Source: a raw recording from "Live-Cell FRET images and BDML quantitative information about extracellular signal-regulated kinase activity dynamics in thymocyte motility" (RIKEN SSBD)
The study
Two-photon time-lapse imaging (840 nm) of T-lineage cells from Lck-EKAREV-NLS mice, in a lymph node in a living mouse, an explanted thymic lobe and thymic slices, to follow ERK activity together with cell motility.

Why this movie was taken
It is one of several recordings of resident thymocytes in the cortex of living vibratome slices; no treatment is recorded. T-lineage cells carry a nuclear FRET biosensor of ERK activity; other cells express tdKeima. Two panels show the same field. Left: green = biosensor (CFP + FRET), magenta = red channel (tdKeima and autofluorescence), blue = probably collagen second harmonic, white = autofluorescent cells. Right: FRET/CFP ratio, blue (1.21, lower ERK activity) through green and yellow to red (1.81, higher); brightness follows intensity. Colour in autofluorescent bodies and dim gaps does not report ERK, and ratio scales are not comparable between movies. Channel identities are inferred. Each panel is 127 µm wide. Single plane, the middle of three 3 µm apart; 20 frames, about 15 s apart, 0 to 4.8 min, starting 4.5 min into the acquisition. Spatially smoothed; no drift or bleaching correction.

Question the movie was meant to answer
How do resident cortical thymocytes move, and how does the ERK biosensor ratio vary between cells and over time?

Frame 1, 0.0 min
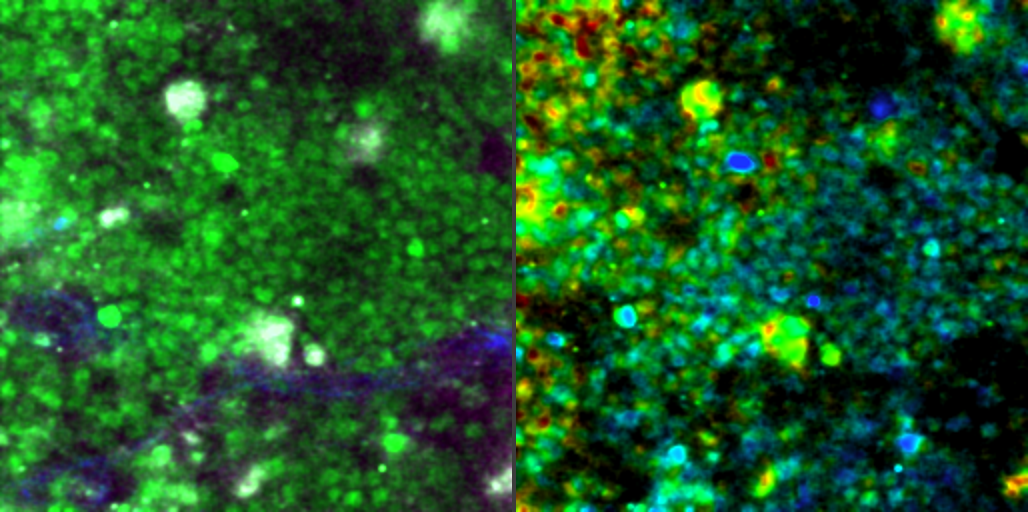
The slice holds living thymic cortex, where immature T cells, most of them normally CD4+CD8+ double-positive thymocytes, crawl through an epithelial meshwork and test their receptors against self-peptide-MHC. Receptor engagement drives Ras, MEK and ERK. ERK then phosphorylates the nuclear EKAREV sensor, which folds so that FRET/CFP rises. In other work, selecting contacts slow thymocytes and ERK activity is linked to reduced motility, so the recording follows movement and ratio in the same cells.

At this moment the thymocytes are packed almost nucleus to nucleus, as small round profiles about 4–5 µm across. A collagen-rich strand, probably a septum or vessel sheath, crosses the tissue through a zone with fewer labelled cells. The larger autofluorescent bodies, roughly 10 µm across, are probably macrophages that clear dying thymocytes; their ratio says nothing about ERK.

Neighbouring thymocytes already differ in ratio, consistent with unsynchronised ERK activity. A few unusually bright nuclei read low; they may be strong expressers with little ERK activity, or unhealthy cells. The ratio also declines broadly from one side of the field to the other. That could be a real regional difference, but dim signal and uneven background could produce it too, so comparisons between close neighbours are safer. One frame cannot show who is moving.

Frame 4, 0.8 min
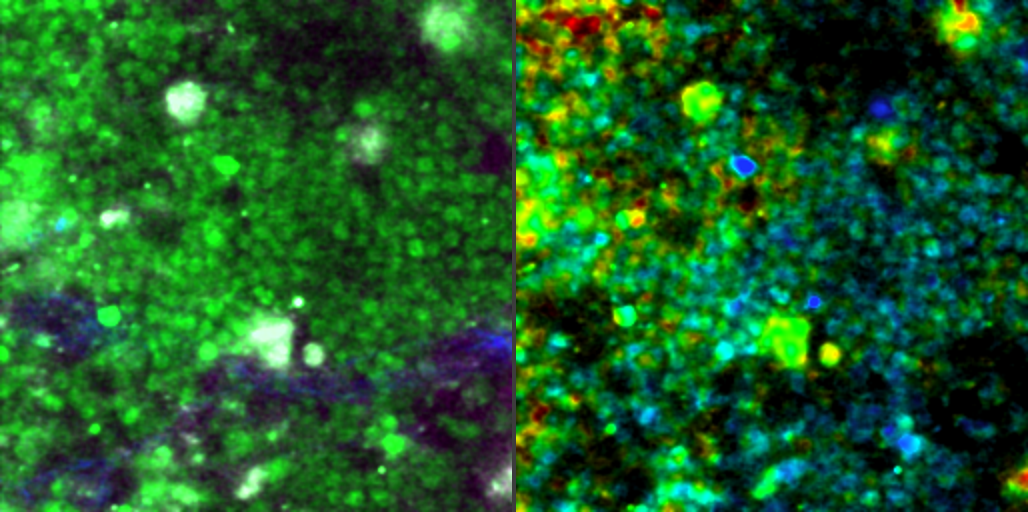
Over these 45 seconds the cortex rearranges locally while its framework holds still. The collagen strand and the large autofluorescent bodies keep their places, so changes among the thymocytes are not tissue drift. The dense small nuclei reshuffle between frames, but they are too alike to follow individually at 15 s spacing. Beside the large autofluorescent body at the strand, a slit free of labelled nuclei widens from about 0.5 to nearly 3 µm; thymocytes may be moving out, or an unlabelled process may be filling the space.

One bright, low-ratio thymocyte changes its nuclear outline from oval to tapered to angular, yet shifts by less than about 1 µm. It is probably squeezing or probing among neighbours without travelling. That makes it less likely to be simply an inert, dying cell. Its ratio stays low throughout. Another bright nucleus in the dense cortex fades, and a compact bright profile about 3 µm across appears below the strand; both probably crossed the focal plane.

No cell shows a convincing ERK pulse yet. The round, bright thymocyte beside the collagen patch alternates between low and middling ratios and ends somewhat higher, but autofluorescent bodies, which cannot report ERK, fluctuate too. The side-to-side ratio difference persists, but its cause remains unresolved.

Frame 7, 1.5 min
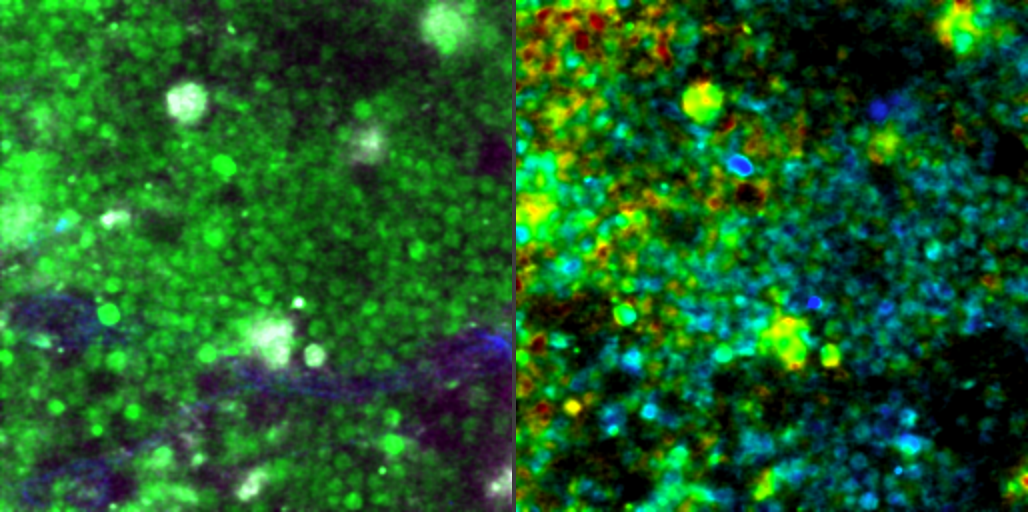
Below the collagen strand, a thymocyte with a high ERK ratio rounds up in a sparser zone. At 0.8 min an elongated nucleus lies 2–3 µm away; its warm leading end advances at 1.0–1.3 min, and by 1.5 min there is one compact, bright, high-ratio nucleus. The cell probably slid forward through a tight space and rounded up, perhaps also rising into the plane. Two or three micrometres in 45 seconds is well within the 6–8 µm/min reported for cortical thymocytes before selection (PMC4528182). ERK activation should mainly redistribute signal between CFP and FRET, so the brightening fits movement and rounding better than a switch-on in place. Another nucleus nearby sharpens but reads low, so close neighbours differ clearly in ratio. That is consistent with cell-by-cell signalling, perhaps reflecting different recent receptor contacts, although no contact is visible.

The slit beside the large autofluorescent body fills in by 1.5 min, as labelled cells move back into it.

The bright, low-ratio thymocyte now varies only slightly in outline, moves less than about 1 µm and stays low. Low ratio therefore does not guarantee travel. The thymocyte beside the collagen patch rounds up from an angular outline and holds a middling ratio of about 1.43–1.50, above its starting value near 1.3; whether this is ERK activation cannot yet be told.

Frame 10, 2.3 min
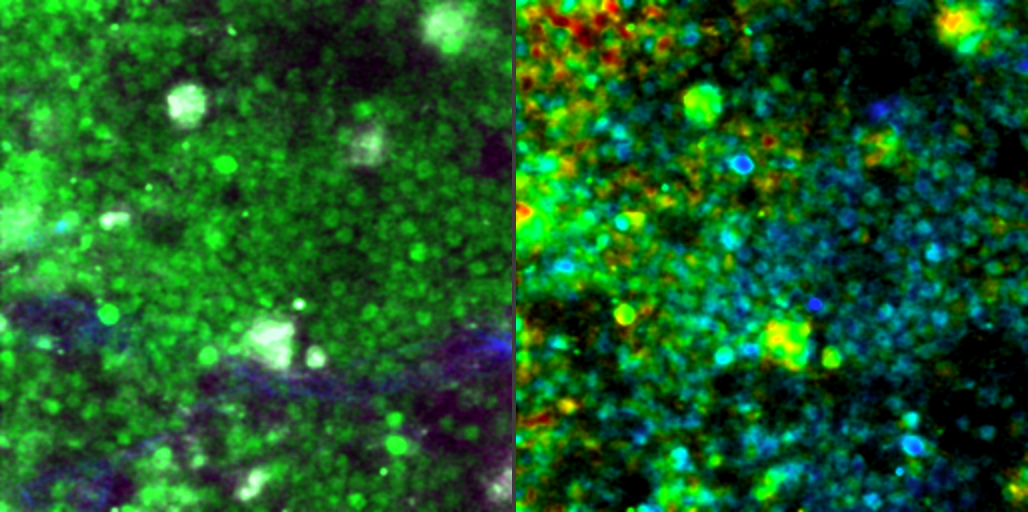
Thymocytes go on filtering through narrow spaces. At 1.8 min a low-ratio nucleus sits squarely in the slit between the large autofluorescent body and its small companion; by 2.0 min it has mostly gone, and by 2.3 min the slit is open again, about 2 µm wide. One thymocyte probably passed through or across it in under a minute.

The high-ratio thymocyte below the collagen strand dims a little but stays compact and warm, shifting only about 1 µm. Its ratio of roughly 1.6–1.7 persists across several frames, so the high reading is a property of the cell rather than a single-frame fluctuation. The compact 3 µm profile near it vanishes between 1.5 and 1.8 min, probably by leaving the plane.

A nucleus in the dense cortex above the large autofluorescent body stays in place while its ratio falls from about 1.53 to 1.35. Falling ERK activity, with phosphatases resetting the sensor, could explain this, but so could measurement noise. A fall in the nucleus left of that body is too small to separate from noise.

The thymocyte beside the collagen patch moves the other way. It reaches about 1.56 by 2.3 min, its highest reading so far, while nearby tissue stays near 1.5. A real, gradual ERK rise is becoming plausible. The bright, low-ratio thymocyte remains both low and confined, with little change in outline.

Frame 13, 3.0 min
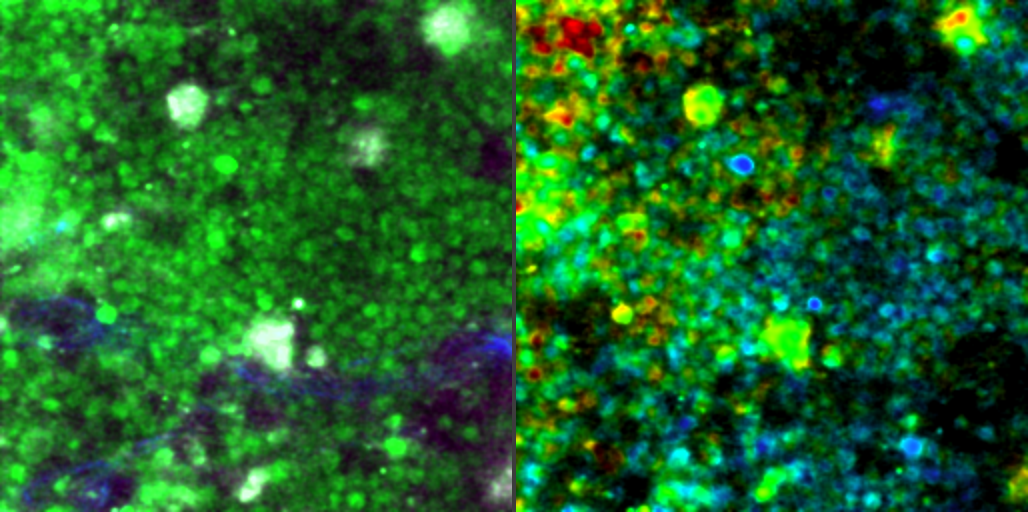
The thymocyte beside the collagen patch now holds a high ratio, about 1.62 in all three frames, after starting near 1.3. Tissue around it stays near 1.5 and the autofluorescent bodies show no such trend, so neither a general detection shift nor mixing with background explains the rise. Its nucleus is still about 5 µm across and shifts less than about 1 µm. Gradual ERK activation over minutes fits: in embryonic stem cells carrying a similar nuclear sensor, ERK pulses last about 10 min (PMC10257726). What would have triggered it here is not visible.

Thymocytes elsewhere keep crossing the thin imaging plane while the tissue framework holds still. A bright, low-ratio nucleus shows for a single frame, at 2.8 min, at the margin of the lower collagen patch. The low-ratio nucleus just above the large autofluorescent body at the strand, dim at 2.3 min, sharpens again in place, probably by a small change in depth. Below the strand, the smaller partner of a bright low-ratio pair shrinks a little but stays beside it.

The nucleus left of that body reads low until 2.8 min, then jumps upward at 3.0 min. The one in the dense cortex rises at 2.8 min and partly falls back. Lasting ERK shut-off therefore looks less likely in both, and bleaching alone would not explain the recovery. Brief ERK fluctuations are possible, but so is measurement noise. The bright, low-ratio thymocyte remains confined.

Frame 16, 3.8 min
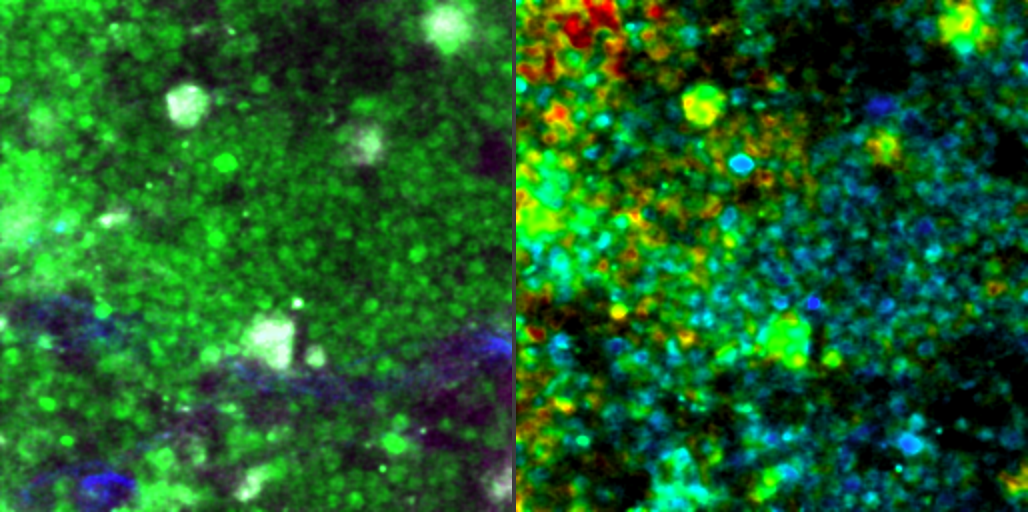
A new object enters the lower collagen patch. Within one 15-second step, at 3.8 min, the channel assigned to collagen shows a bright arc about 14 µm long there, while the strand and the autofluorescent bodies are unchanged, so the whole tissue has not shifted in depth. A fibre may have been pulled into the plane, or a cell with signal in that channel may be squeezing in.

Thymocytes still shift in depth without clear tracks. A faint spot below the strand sharpens over 3.5–3.8 min into a compact nucleus with a low-to-middling ratio. The high-ratio thymocyte nearby brightens again and stays warm, within about 3 µm of where it rounded up, so a strong ERK signal and slow displacement coincide in this one cell.

The thymocyte beside the upper collagen patch keeps its high ratio as it contracts to a smaller profile and shifts about 1 µm, by moving, rounding or partly leaving focus. The hot rim at 3.3 min is probably misregistration or noise, since a small nucleus should mix its sensor quickly. The nucleus left of the large autofluorescent body loses most of its 3.0 min jump, favouring fluctuation over sustained ERK activation.

The slit beside that body stays open, about 2 µm wide. The bright, low-ratio thymocyte remains confined.

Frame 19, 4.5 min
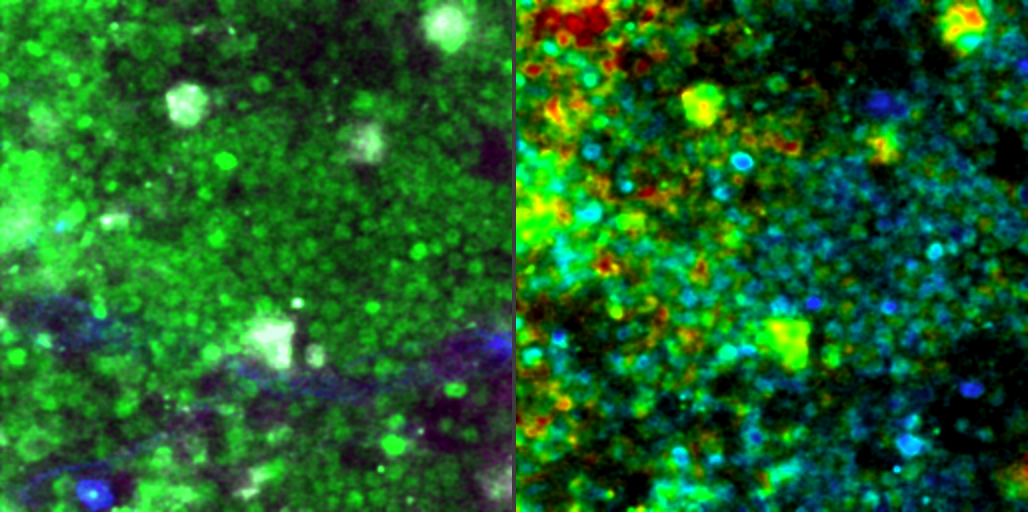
Thymocytes continue to enter the imaging plane, and the newcomers read low for ERK. A bright, very low-ratio nucleus appears in the sparse zone below the strand only at 4.5 min, without a visible approach, so it probably arrived from another depth. Another low-ratio nucleus shows between the large autofluorescent body and the bright, low-ratio thymocyte from 4.3 min. A third, in the dense cortex to the right of that body, does not arrive but brightens in place, probably rising into focus. Low ERK would fit active travel, but so few arrivals cannot establish that link. The high-ratio thymocyte below the strand dims almost to background at 4.3 min and is back, still warm, at 4.5 min, which fits a brief excursion in depth.

The thymocyte beside the upper collagen patch climbs to its highest ratio, about 1.7, at 4.3 min, then drops to about 1.57 at 4.5 min. Autofluorescent bodies hold roughly steady, so a shared detection shift does not explain the drop. One 15-second step is fast for sensor dephosphorylation, however, and the nucleus is now small and beginning to dim, so defocus or noise remains likely.

The bright arc at the lower collagen patch becomes, by 4.0 min, a rounded body about 8 µm across that keeps its size. Rounding up this quickly suits a cell better than a fibre, but nothing identifies it; tdKeima signal does not rise there. The bright, low-ratio thymocyte still changes shape slightly without travelling.

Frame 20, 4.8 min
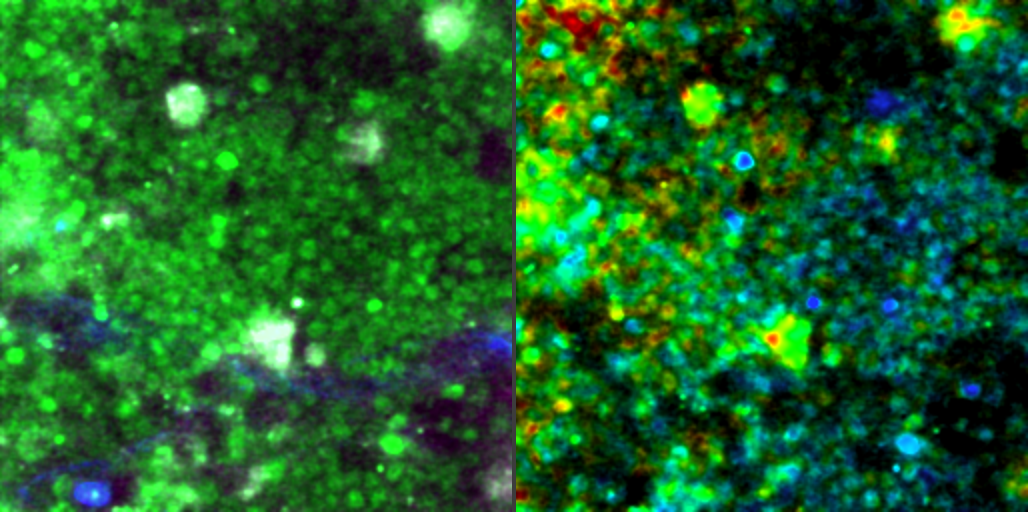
Thymocytes swap places within single 15-second steps, again mostly through depth. In the dense cortex to the right of the large autofluorescent body at the strand, a bright, fairly low-ratio nucleus that had held its position since the start disappears with no sideways track. Between that body and the bright, low-ratio thymocyte, another low-ratio nucleus appears against a stationary neighbour with a middling ratio. It could be a nucleus lost about 8 µm away, but that jump would need roughly 30 µm/min, far above the 6–8 µm/min reported for cortical thymocytes before selection (PMC4528182), so arrival from another depth is likelier.

The small unlabelled gap below the bright, low-ratio thymocyte, present throughout, looks slightly wider; an unlabelled stromal cell may occupy it. The bright cell itself rounds up, still confined and low. The slit beside the large autofluorescent body is still open.

The thymocyte beside the upper collagen patch reads about 1.63 again, weakening the case for a real ERK drop at 4.5 min. Its rise from about 1.3 is the clearest change within one cell in the movie and is as large as the differences between neighbours. Low ratio does not reliably mark travelling cells.

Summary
Cortical thymocytes test their receptors on stromal cells. Receptor engagement activates ERK, which phosphorylates the nuclear sensor and raises FRET/CFP; phosphatases reset it. In other work, strong receptor ligands arrest thymocytes within minutes (PMC3660248), and high ERK activity is linked to slower migration.

Here, densely packed thymocytes change places within a framework of collagen and autofluorescent, probably phagocytic, cells that holds still to within about 1 µm. A high-ratio thymocyte below the strand rounds up by 1.5 min and stays warm and nearly in place to the end, dipping from view only around 4.3 min. Low-ratio nuclei appear abruptly at 4.3–4.8 min, most with no sideways approach, so they probably crossed the thin imaging plane.

A bright, low-ratio thymocyte deforms most in the first minute, then only slightly, and stays within about 1.5 µm. The thymocyte beside the upper collagen patch warms from about 1.3 to 1.6 by 2.5–3.0 min and stays high, while its profile shrinks and it shifts about 3 µm overall. The slit beside the large autofluorescent body opens by 0.8 min, is filled at 1.5–2.0 min as a low-ratio nucleus passes, and is open again from 2.3 min to the end. The lower collagen-like patch gains a bright arc at 3.8 min that becomes a compact body from 4.0 min.

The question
The movie answers partly. It shows clearly that ERK ratio differs between close neighbours, as at 0.0, 1.5 and 4.8 min, where low and warmer nuclei lie within micrometres of each other. Over time most nuclei only fluctuate around a steady ratio. One thymocyte warms progressively, more than any other bright nucleus measured, while surrounding tissue and autofluorescent bodies show no such trend. Regional ratio follows regional brightness, here and in two sister recordings, so uneven background or depth may cause the side-to-side difference, although regional signalling is not excluded.

Movement is only partly resolved. Some nuclei stay confined for minutes, and others come and go, probably through depth. Crowding, 15 s spacing and a single plane prevent reliable tracks or speeds, so no link between ERK and motility is established. The confined, low-ratio cell shows only that low ratio does not guarantee travel.

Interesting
1. The bright, low-ratio thymocyte deforms without travelling, most strongly at 0.3–0.5 min, and its profile shrinks by about 30% by 4.8 min. It may be probing, trapped by neighbours, unhealthy or slowly leaving focus. I am confident of the confinement, but not of its cause. A membrane label, a death dye and longer z-stacks would separate these.

2. The thymocyte beside the upper collagen patch raises its ratio steadily. Most of the rise comes by 3.0 min, before most of the shrinkage and before it dims, and it exceeds the ratio of its surroundings, so loss of focus alone is a poor explanation. Minutes-long ERK activation is plausible; early nuclear condensation is not excluded. Confidence that the ratio rose is high; that it reports ERK, moderate. A MEK inhibitor or a non-phosphorylatable sensor would test ERK, and volumetric imaging with annexin V would test condensation.

3. The lower collagen-like signal changes from faint strands at 3.5 min to an arc at 3.8 min and a compact body, about 8 µm across, from 4.0 min. A fibre may be pulled or tilted into focus, or, more likely from the speed and rounding, a cell with signal in that channel has entered. The change is clear; its identity is not. Wavelength tuning, polarisation and stromal labels could distinguish harmonic signal from fluorescence.

